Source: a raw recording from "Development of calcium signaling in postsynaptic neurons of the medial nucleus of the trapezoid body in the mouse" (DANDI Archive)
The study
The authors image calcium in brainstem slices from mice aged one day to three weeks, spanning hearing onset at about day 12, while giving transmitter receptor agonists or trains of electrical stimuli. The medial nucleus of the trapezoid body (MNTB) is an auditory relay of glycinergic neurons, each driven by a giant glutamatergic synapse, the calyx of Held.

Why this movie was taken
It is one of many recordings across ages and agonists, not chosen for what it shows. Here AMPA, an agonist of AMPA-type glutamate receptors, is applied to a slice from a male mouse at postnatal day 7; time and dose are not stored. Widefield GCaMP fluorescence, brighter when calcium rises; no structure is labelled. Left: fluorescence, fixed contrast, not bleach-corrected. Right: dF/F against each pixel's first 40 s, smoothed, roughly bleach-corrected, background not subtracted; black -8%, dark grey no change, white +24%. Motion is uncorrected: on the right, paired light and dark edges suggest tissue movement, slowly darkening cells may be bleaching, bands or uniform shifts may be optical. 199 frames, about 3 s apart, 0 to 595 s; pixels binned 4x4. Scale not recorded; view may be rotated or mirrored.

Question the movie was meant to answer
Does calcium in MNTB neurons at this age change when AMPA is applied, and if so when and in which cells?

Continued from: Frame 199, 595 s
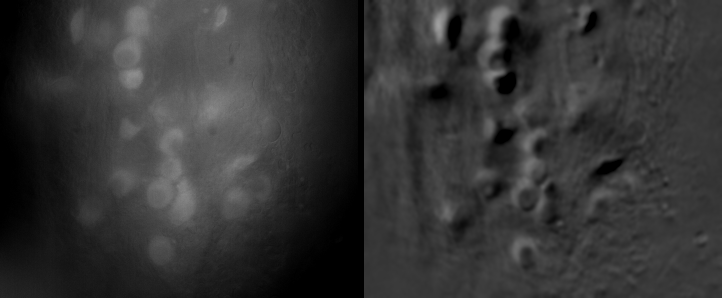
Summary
MNTB principal neurons normally receive glutamate from the calyx of Held. Bath AMPA bypasses the calyx, so calcium can enter through AMPA receptors, voltage-gated channels opened by depolarization, or both, while pumps, exchangers and stores clear it. One brief spot of probable calcium appeared on the blurred soma near the top at 9-15 s; otherwise the neurons stayed at baseline until about 159 s. The far-left blurred cell then led, and by 171 s many somata had filled. Some levelled off by about 183 s, while the middle chain, the lower-right cells and the tissue between cells kept rising to an overall peak near 225-235 s. The tissue rise reached about 8-15% and is probably neuropil and out-of-focus cells, with scattered light, rather than a lamp change. From about 235 s the responders dimmed and, at the same time, swelled. By 595 s the lowest soma's outline had nearly doubled in area and those of the round and dim-centred somata had reached about 1.6 times, while the spindle-shaped cell did not grow and the triangular one grew little. Dilution and bleaching of GCaMP make the late calcium level uncertain. No second response followed.

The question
Partly. Calcium rose in many MNTB neurons from about 159-171 s: the far-left blurred cell first, then the blurred soma near the top, the lowest soma, the lower part of the tall body, the dim-centred cell, the round soma, the middle chain and blurred cells on both sides. The frames at 183 and 213 s show filled somata that are absent at 0 s. The triangular and spindle-shaped cells showed no rise of their own even when followed through the drift. The upper-left elongated cell and the bright cell below the dim-centred one gained at most a few percent, possibly light from neighbours; the upper-right cell showed no clear rise. Shared onset makes AMPA the likely cause, but without application time or an antagonist the movie cannot prove it or give the latency. Recovery is not established: brightness per area fell close to its start, but light summed over the lowest soma stayed about 30% above baseline.

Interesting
1. The cells that responded swelled progressively, from about 235 s to the end, while most non-responders changed little. Sustained depolarization probably loads them with salt and water, although how water enters neurons is debated [PMC8536653]; early excitotoxic injury is possible. Outlines grew without blurring, which argues against defocus. Confidence: high for the growth, moderate for the cause. Test with z-stacks and a calcium-independent volume dye, with and without an AMPA antagonist or altered chloride.

2. Cells bright at the start mostly failed to respond. They may have high resting calcium, near-saturated GCaMP, poor health or few AMPA receptors. Confidence: moderate for the pattern, low for the cause. Test with ratiometric calcium imaging, a viability dye, and patch recording of AMPA currents.

3. Somata and surrounding tissue kept different time courses: the far-left cell reached half its rise at about 162 s, most somata at about 174-186 s, and the tissue at about 192 s. Agonist access, receptor number or slow loading of neuropil could explain this; scattered light contributes. Confidence: moderate for the order, low for the cause. Test with two-photon imaging, local AMPA puffs, and a tracer dye in the bath to time arrival.

